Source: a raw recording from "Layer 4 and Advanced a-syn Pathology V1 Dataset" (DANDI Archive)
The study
Alpha-synuclein preformed fibrils, which seed Lewy-like aggregates, were injected into mouse primary visual cortex (V1). Neuronal calcium was then imaged there in vivo, in layer 4 (3-6 months after injection) and, in another mouse line, at an advanced stage of pathology.

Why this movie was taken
It is one of many runs in the collection, not chosen for its content, and may be uneventful. Live Scnn1a-Cre:GCaMP8s mouse 1160, V1, 6 months after injection; whether it received fibrils or was a control is not stated. The run is labelled DG, read as drifting gratings; stimulus times are not stored. Two-photon GCaMP8s, mainly in layer 4 excitatory neurons, brightens when they fire; it does not label aggregates. Left: fluorescence, fixed contrast. Right: dF/F above each pixel's 30th percentile in this clip, black 0% to white +70%; fine speckle is noise, embossed edges are tissue motion. Raw 10 Hz frames 461-1060 of 1500, averaged in fours: 150 frames, 0.4 s apart, 0-59.6 s (clip time). Brief events are blurred by averaging. Frames are rigidly aligned (largest shift 1 px), smoothed and downsized; bleaching is not corrected. Scale not recorded; orientation may be rotated or mirrored.

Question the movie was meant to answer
Which labelled cells, if any, change in fluorescence during this visual stimulation run, when, where, and are any changes shared between cells?

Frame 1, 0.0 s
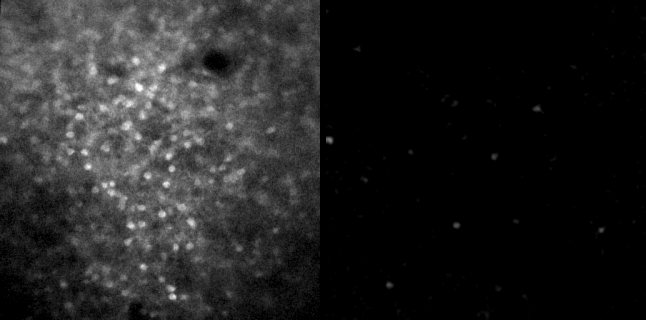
Layer 4 of V1 is the cortex's main input stage for vision: its small, densely packed excitatory cells receive thalamic drive and pass it to neurons in other layers. When one of these cells fires, calcium enters through voltage-gated channels and GCaMP8s brightens, then dims as calcium is pumped out and buffered. Drifting gratings normally recruit subsets of such cells according to orientation, direction and receptive-field position, so this run can probe whether cells respond alone or together. Alpha-synuclein aggregates could disturb that by altering synapses or excitability, but this mouse's treatment is unknown and aggregates are unlabelled.

At the start the population is mostly quiet. Many compact somata are bright in raw fluorescence, sitting in a hazy glow that is probably neuropil plus out-of-focus cells, yet nearly all of them sit near their own baseline in dF/F. Resting brightness therefore reflects indicator level and focus as well as firing. Only a handful of scattered, soma-sized spots are modestly elevated, including one cut by the border of the imaged field, which fits sparse, independent firing or calcium decaying from earlier spikes. The round dark gap among the cells is probably a blood vessel, which contains no indicator. Whether a grating is on now cannot be told.

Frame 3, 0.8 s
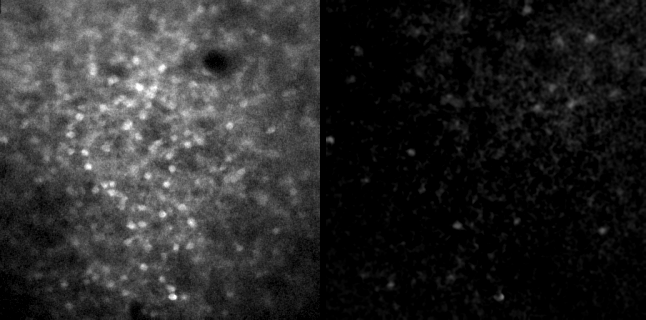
The tissue around the probable vessel is brightening together, mostly as a weak, diffuse rise rather than strong firing of single cells. The rise appears there first, at 0.4 s, and by 0.8 s extends faintly over much of the field. Because it fills the space between somata, it is probably a neuropil signal: calcium in many dendrites and axons, plus out-of-focus cells, as shared input arrives. A visual response, a change in arousal or locomotion could each do this, but so could a slight focus shift or a change in blood volume, so a grating onset cannot be inferred.

A few soma-sized spots within the glow rise modestly, possibly cells joining in. Meanwhile, several cells elevated at the start have faded, which fits calcium being cleared after earlier spikes. One cell far from the vessel brightens at 0.8 s, though its crescent-shaped dF/F signal could partly reflect motion.

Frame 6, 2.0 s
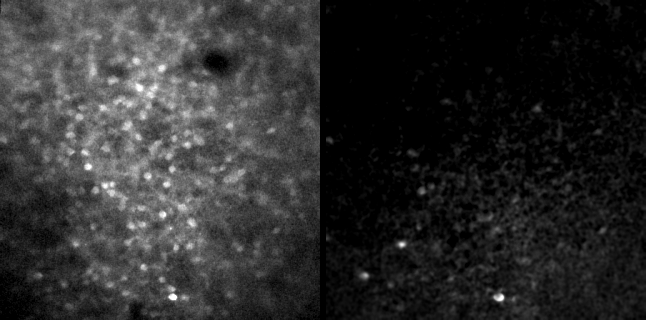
Three well-separated layer 4 cells, all on the side of the field away from the vessel, probably begin firing within the same second. Each is weakly to moderately up at 1.6 s and clearly brighter at 2.0 s (about 35-55% above baseline), as calcium entry outpaces clearance. One is the cell that earlier showed a crescent; its whole soma now fills in, so real activity is more likely than motion alone. Shared timing could mean common visual input or a change in arousal, but one coincidence cannot show it. Before them, two neighbouring cells brighten together at 1.2 s, then part: one declines nearly to baseline by 2.0 s, fitting a brief burst followed by calcium clearance, while the other stays at about 25%, so it probably keeps receiving spikes.

The diffuse rise leaves the vessel side and by 2.0 s occupies the opposite part of the field. It fades out as a smooth gradient across the tissue, as neuropil calcium would if input shifted between parts of the local map. A slight tilt or focus change remains possible.

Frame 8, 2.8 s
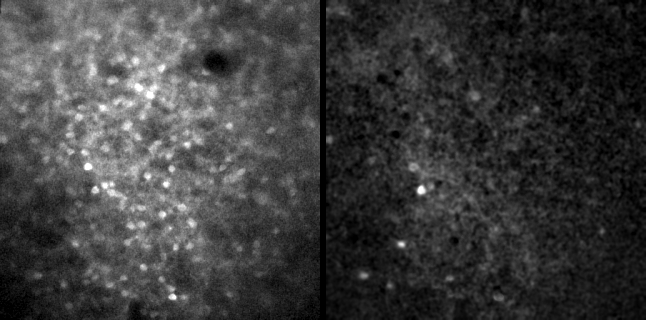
The three layer 4 cells that rose together now part ways, so their shared onset did not become a shared response. One falls sharply by 2.4 s and is only a faint ring by 2.8 s, as expected if firing stopped and calcium was cleared. The second fades slowly, while the third stays bright, probably still receiving spikes. Meanwhile a different cell, modestly raised at 2.0 and 2.4 s, jumps to the strongest signal in the field at 2.8 s, probably a burst; its immediate neighbour weakens instead, so being adjacent does not make them fire together. Two other somata rise weakly by 2.8 s, one ring-shaped, as expected for GCaMP largely excluded from the nucleus.

The diffuse rise now covers most of the field, including tissue that was at baseline at 2.0 s, and is patchy. A few soma-sized spots stay dark within it, which fits silent cells amid active neuropil, but focus or light changes remain possible.

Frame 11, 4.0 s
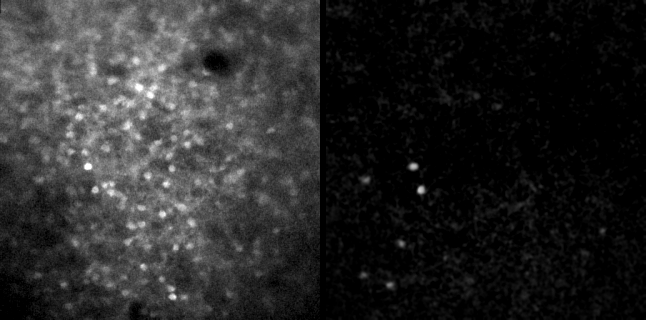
Two nearby layer 4 cells now dominate, but their bursts are staggered. The upper one, a faint ring beside the bursting cell at 2.8 s, jumps to match it by 3.2 s, probably a burst of spikes. Both stay bright at 3.6 s and dim by 4.0 s, as calcium clearance overtakes entry. Shared local input could overlap them, but the staggered onset argues against a single common trigger. The third cell of the earlier trio halves between 3.2 and 4.0 s, while a cell off to the side of the pair rises weakly by 4.0 s, so activity is still sparse and individually timed.

The diffuse rise vanishes nearly everywhere between 3.2 and 3.6 s. Dim and bright tissue both lose about a tenth of their own fluorescence, so evenly added stray light is unlikely, because it would take the same amount from each. Fine cellular contrast falls only half as much, which also argues against a simple change in excitation or detection. Loss of neuropil calcium fits better: jGCaMP8 indicators give strong neuropil signals and decay rapidly after a grating ends (PMC10060165). A focus change is not excluded. The pair outlasts the loss, so its signals are probably genuine activity. The dark somata vanish too, but values below baseline are clipped, so this says nothing about those cells.

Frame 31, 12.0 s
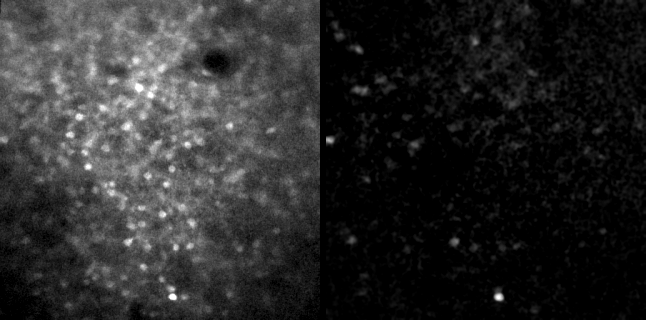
Layer 4 activity spreads to different cells, and by 9.2 s some of it is shared. As the earlier pair's lower cell keeps fading, a cell outside the pair jumps to about 54% above baseline by 5.2 s and nearly 70% at 5.6 s, probably a burst. The pair's upper cell fires again from 5.2 s, holds through 7.2 s and fades to baseline by 12.0 s, while a close neighbour peaks near 9.6 s, so these local bursts are again staggered. Far from them, three cells climb together to 45-70% by 9.2 s and stay strong at 10.0 s. Two then fade, while the third, one of the trio of 2.0 s, stays bright to 12.0 s, so a shared drive probably ended differently in each cell, perhaps because of tuning or spike count. A cell at the border of the imaged field brightens by 10.8 s and is already dimming.

Several somata on the side opposite the vessel stay weakly raised from 8.0 s, with more joining by 11.2 s. This could be sustained firing or slow focus drift.

The diffuse rise returns by 5.6 s, peaks at 9.2 s as the three distant cells come up, and persists with brief dips until it collapses between 11.2 and 11.6 s. Shared input reaching neuropil and cells together would explain the 9.2 s coincidence. Again all tissue loses a similar fraction of its fluorescence, as neuropil would but evenly added light would not. Two endings cannot establish a rhythm.

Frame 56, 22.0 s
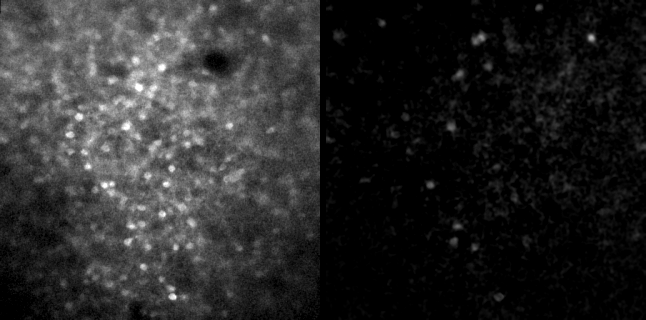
Layer 4 activity passes through a lull before a small local group near the probable vessel becomes active together. First, the cell that dominated at 12.0 s fades, while one of its partners from 9.2 s fires again, reaching about 60% above baseline at 14.8 s and remaining the strongest signal through the quiet near 16.4 s. Two cells of the group are up at 18.0 s; an adjoining pair follows, one cell by 18.4 s and its partner by 19.2 s, and all four remain raised at 22.0 s. A separate cell away from the vessel jumps with them at 18.4 s. Shared visual or arousal input, or recurrent excitation, could sustain the group, but its staggered onsets show it does not fire as a unit. A cell beyond the vessel rises separately, peaking near 20.8 s and then dimming.

The diffuse rise is lost between 15.2 and 16.0 s and again between 19.2 and 19.6 s. With the loss after 11.2 s, these fall 4 s apart, so a stimulus cycle of about 4 s is plausible. A further loss at 13.2 s does not fit it. The signal returns within about 1.2 s of the 19.6 s loss and lies mostly on the vessel side by 22.0 s, so it is not simply on or off. The group outlasts the collapse, supporting genuine somatic activity.

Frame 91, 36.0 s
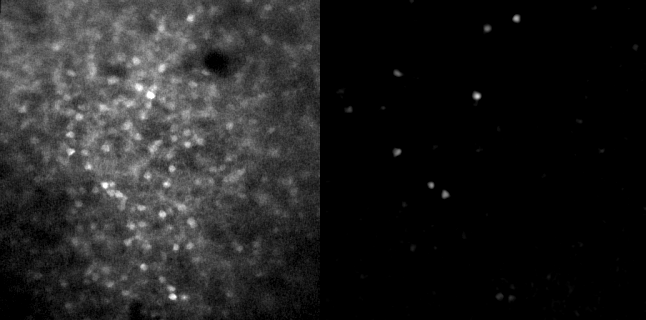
Layer 4 goes through its most widely shared activity so far, followed by two further partly shared bouts. Two nearby cells jump together to 45-50% above baseline at 23.6 s; cells far from them join over the next 1.6 s, including the one that burst at 5.6 s, until at least ten are clearly up at 25.2 s. The diffuse signal then reaches its highest level yet, so input probably reaches much of the field at once, through a grating, arousal or recurrent excitation. The tissue shifts slightly at 23.6-25.6 s, so only whole somata count here, not embossed edges.

After a quiet gap near 28 s, one cell fires from 29.2 s, and three others, far apart, jump together at 30.8 s. They wind down unequally, and the one near the vessel stays bright to 36.0 s. In the last bout a cell bright at 32.4 and 34.0 s is followed at 34.4 s by its neighbour and a distant cell; a further cell joins only at 35.6 s. Responses thus overlap in time but differ in onset and duration, as differently tuned cells might.

The diffuse rise collapses after 27.2, 31.2 and 35.2 s, spaced 4 s apart like the earlier losses. This supports a stimulus cycle of about 4 s, although a drop at 26.0 s and another at 32.8 s show other fluctuations. Bright and dim tissue lose a similar fraction, which favours neuropil calcium over added light; focus changes could still contribute.

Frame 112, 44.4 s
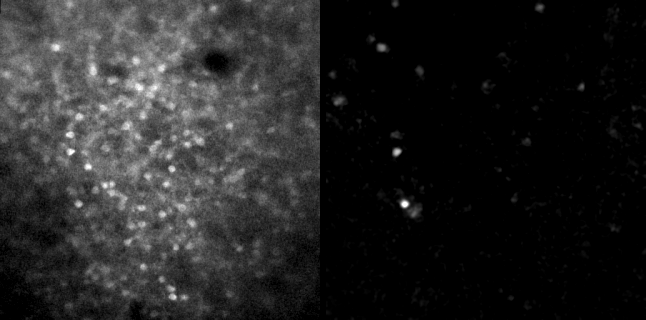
Layer 4 first falls almost silent, then fires in a staggered sequence. The whole field reaches its lowest fluorescence so far at 36.4-36.8 s. From 37.6 s a local cluster wakes: the cell that joined at 35.6 s, which had returned to baseline, fires again, a cell active in the previous bout peaks at 38.4 s, and a third nearby peaks at 39.2 s. One cell elsewhere goes from a faint ring at 40.4 s to a strong signal by 40.8 s and has largely faded by 42.8 s, fitting a brief burst followed by calcium clearance. The returning cell peaks again at 41.2-41.6 s and at 43.6 s, so it probably received at least three bouts of drive. A cell not far from it, near baseline at 42.4 s though it fired at 30.8 s, jumps by 42.8 s and remains the strongest at 44.4 s. Several cells beyond this pair, on the side away from the vessel, brighten with its jump, a partial overlap that hints at shared input.

The diffuse rise peaks at 39.2 s and is gone by 40.0 s, returns strongly by 43.2 s and is mostly gone by 44.0 s. Both losses fall on the suspected 4 s cycle, although a smaller rise also ends at 42.0 s. The active somata outlast these losses.

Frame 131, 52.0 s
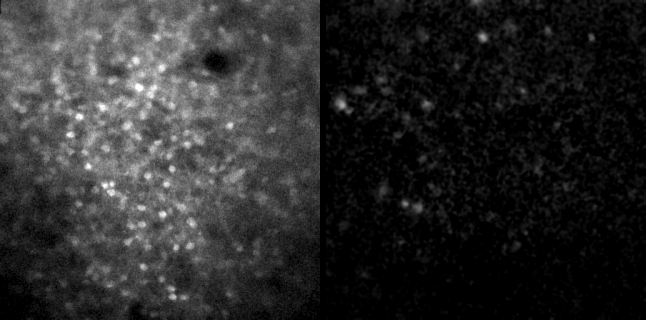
Layer 4 firing shifts again. At 45.2-46.0 s several separated cells peak close together, including one that was active around 38.4 s, while the strong pair of 44.4 s is still up; they then fade at different rates, so an overlapping drive ends unequally. By 51.2 s a loose group of cells on the side away from the vessel brightens together. One of them, near the border of the imaged field, is a cell raised at 44.4 s that had faded to baseline by 49.6 s. Its return with mostly different companions fits overlapping visual tuning or fluctuating shared drive. By 52.0 s most of the group is dim, but that cell and another, nearer the vessel, which was at baseline at 50.4 s, remain clear. The strongest cell at 44.4 s is much weaker, as expected once spiking slows and calcium is cleared, while its immediate neighbour, which peaked at 47.2 s, is now comparable.

The diffuse rise now comes and goes faster, with peaks near 45.2, 46.8 and 48.4 s. Losses after 47.2 and 51.2 s fit the suspected 4 s cycle, but those after 45.6 and 48.4 s do not, so the rhythm is only part of the signal. When the field dims at 49.6 s the weaker somata dim too, partly because the diffuse signal adds to every soma; the strongest cell stays near 30%.

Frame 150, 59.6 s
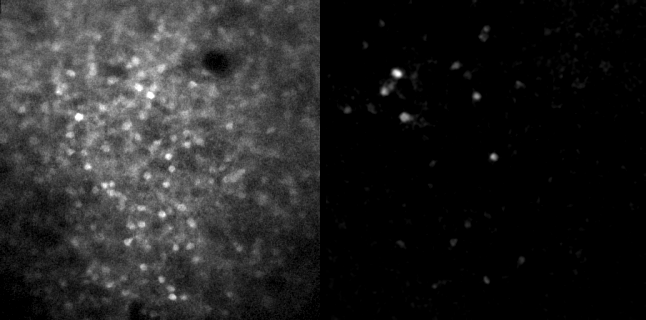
Layer 4 firing again passes between cells, ending in a small local group on the side away from the vessel. A member of the trio of 2.0 s fires again, from 53.6 to 56.0 s, peaking at about 60% above baseline, without its former partners at that strength. At 55.6 s the cell near the border of the field is bright again beside a neighbour, together with a distant cell; all three then fade unevenly. One cell of the new group jumps by 57.2 s and weakens by 58.0 s, before the cell beside it climbs to its peak at 58.8 s. The diffuse signal is rising then, so this exchange probably reflects separate firing. Both are strong at 59.2 s, joined by a third nearby, while a distant isolated cell, new at 58.8 s, is up and the earlier distant cell partly recovers. Shared input could overlap these cells without synchronizing them.

The diffuse rise collapses between 59.2 and 59.6 s, on the suspected 4 s cycle, and most active somata dim with it. But it peaks at 55.6 s, where the cycle predicted a fall, and is lost instead by 56.4 s and again by 57.6 s, so a fixed cycle does not explain everything. Somatic activity is real but sparse and mostly staggered; the field-wide change behaves more like neuropil calcium than added light, with focus not excluded.

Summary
Layer 4 excitatory cells receive visual input from the thalamus; when they spike, calcium enters and GCaMP8s brightens, then dims as calcium is cleared. Here most labelled cells stay near baseline at any moment, while a small, changing minority fires. Three separated cells rise together at about 2.0 s, then part ways; a nearby pair follows in staggered bursts at 2.8-3.2 s. Three distant cells come up together by 9.2 s, and a local group near the probable vessel is active around 18-22 s. The most widely shared event is at 24-25.6 s, when at least ten cells and the diffuse signal peak together. Separated cells jump together again at 30.8 s, the field falls almost silent at 36.4-36.8 s, and firing then passes through new and returning cells to a local group at 57-59.6 s. A diffuse rise between cells comes and goes, tending to end on a 4 s cycle. All tissue gains and loses a similar fraction of its fluorescence, which argues against evenly added screen light, and fine cellular contrast changes only about half as much, which argues against a simple gain change. Neuropil calcium is the likeliest source; focus may contribute.

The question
Largely answered. Individual cells clearly change: soma-sized signals rise and decay at, for example, 2.8, 5.6, 9.2, 25.2, 30.8, 42.8 and 59.2 s. Some changes overlap, both between distant cells (2.0, 9.2-10.0, 24-25.6, 30.8 and 34.4 s) and within local groups (22.0 and 59.2 s), but onset and duration usually differ. The most widely shared change is the diffuse signal; it also adds to somatic signals, so correlations taken from uncorrected dF/F would be inflated. Its 4 s rhythm is probably linked to the gratings, but without stimulus times the movie cannot show which single-cell changes are visual responses, nor any tuning. With treatment unknown and aggregates unlabelled, it says nothing about synuclein.

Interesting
1. The diffuse signal has a period close to 4 s: 12 of 15 possible falls occur on that grid, the exceptions being near 7.2, 23.2 and 55.2 s, and extra losses occur between. The same period appears in another grating run from this mouse and in runs from two other mice, but not in this mouse's spontaneous run; a further mouse's grating run lacks it. A stimulus cycle is therefore likely. In other work, V1 neuropil responds to gratings more reliably than nearby somata and coherently over at least 200 micrometres (PMC5519560). Test with stimulus logs and a calcium-independent reference channel.

2. Cells return with different companions. One of the trio of 2.0 s is among the strongest at 9.2-12.0 s and another at 53.6-56.0 s; the cell of 5.6 s fires again in the shared event at 24.4-25.6 s; and cells of 29-31 s return at 42.8 and 57.2 s. Overlapping tuning or varying excitability could do this. Recurrence is fairly certain, its cause is not; test with repeated gratings of known direction.

3. Neighbours fire in staggered bursts (2.8-3.2 and 57.2-58.8 s). This could reflect recurrent excitation or different tuning; confidence is low. Test with faster imaging, neuropil-corrected traces, shuffled controls and single-cell photostimulation.

